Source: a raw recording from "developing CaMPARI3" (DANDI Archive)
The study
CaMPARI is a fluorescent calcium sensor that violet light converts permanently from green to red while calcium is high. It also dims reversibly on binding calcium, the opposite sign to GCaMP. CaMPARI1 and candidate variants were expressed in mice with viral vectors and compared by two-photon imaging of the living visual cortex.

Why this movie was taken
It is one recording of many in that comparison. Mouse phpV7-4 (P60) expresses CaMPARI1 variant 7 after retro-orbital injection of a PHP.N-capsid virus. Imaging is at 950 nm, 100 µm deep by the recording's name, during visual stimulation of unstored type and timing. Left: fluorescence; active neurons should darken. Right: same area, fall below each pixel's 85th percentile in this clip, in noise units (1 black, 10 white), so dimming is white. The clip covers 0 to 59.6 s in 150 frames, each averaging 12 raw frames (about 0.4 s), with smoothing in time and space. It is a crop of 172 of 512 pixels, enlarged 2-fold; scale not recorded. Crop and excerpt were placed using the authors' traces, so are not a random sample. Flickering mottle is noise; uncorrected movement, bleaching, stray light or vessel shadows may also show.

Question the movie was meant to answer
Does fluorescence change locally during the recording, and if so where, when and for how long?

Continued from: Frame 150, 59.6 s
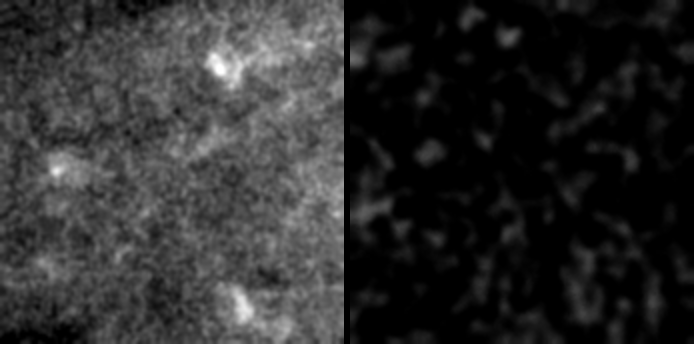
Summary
CaMPARI1 variant 7 dims when calcium entering an active neuron binds its calmodulin, and should brighten as pumps and exchangers clear that calcium. The left probable neuron gave the strongest local change. It was about 12% down at 0.0 s and lost most of its own deficit between 1.6 and 3.2 s. After a shared dip of all cells at 4 to 8 s it was bright from 8.8 s to about 32 s. It dimmed again from about 33 s, stood clearly above its surroundings from 35 s, reached 13% at 38.8 s and 14% at 44.8 s with a partial recovery at 43.6 s, and kept a 5% tail to 48.0 s.

The upper bright cell dimmed in step with parts of this, by 8 to 10% near 5, 33, 38.8, 42 and 44.8 s. The lower bright cell dimmed alone by about 9% at 49.2 s, for about 2 s. A patch of neuropil dimmed by about 10% at 30.8 s, and weakly again at 40.4 s. The neuropil fell together by 3 to 5% several times, including 0, 5, 22, 33, 38 to 45 and 55 s. Cells kept their outlines throughout, within noise, and nothing shifted sideways appreciably, so movement in depth is not supported as the main cause.

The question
Yes, fluorescence falls locally, chiefly on the left probable neuron: from before 0.0 s to about 3 s, and from about 35 to 48 s. The frames at 0.0, 38.8 and 44.8 s show these deficits, 43.6 s shows partial recovery, and 22.0 and 59.6 s show the soma near its bright level. Persistence while the neuropil was quiet, at 1.2 to 2.0, 36.0 to 36.8 and 47 to 48 s, favours calcium, as does dimming of the whole soma with no change of shape. Equal falls of the neuropil at 22 and 55 s left this cell's contrast intact. The lower bright cell's fall at 49.2 s is a second, briefer candidate. Uniform defocus of a single soma cannot be excluded completely, and whether stimuli drove any of this cannot be judged without their timing.

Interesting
1. The left cell's second dimming lasts about 13 s and has several peaks. Sustained or repeated firing, the slow calcium unbinding known for CaMPARI1 [PMC6202339], or slow calcium in a glial cell could produce this. Confidence that calcium contributes is moderate. In another mouse with the same variant, one cell dimmed by nearly 20% and recovered over more than 15 s with its field almost steady, so such a time course is possible. A calcium-insensitive red marker, cell-type labelling and simultaneous electrical recording would test it.

2. The left and upper cells dim together beyond the neuropil, most clearly at 38.8 and 44.8 s. Shared input, arousal or a common artefact could link them. Confidence is low to moderate. Another recording of this mouse also shows a cell dimming by 13 to 15% as its field falls 4 to 6%. Running and pupil records with known stimuli would help.

3. The neuropil dims and recovers together over seconds, roughly in proportion to its brightness, which argues against stray light. Neuropil activity in mouse visual cortex is coherent over at least 200 µm [PMC5519560], and calcium-insensitive GFP also appears to dim there during gratings because of blood [PMC12119086]. The shared change is secure, its cause is not. Calcium-insensitive GFP and a vessel dye would separate these.

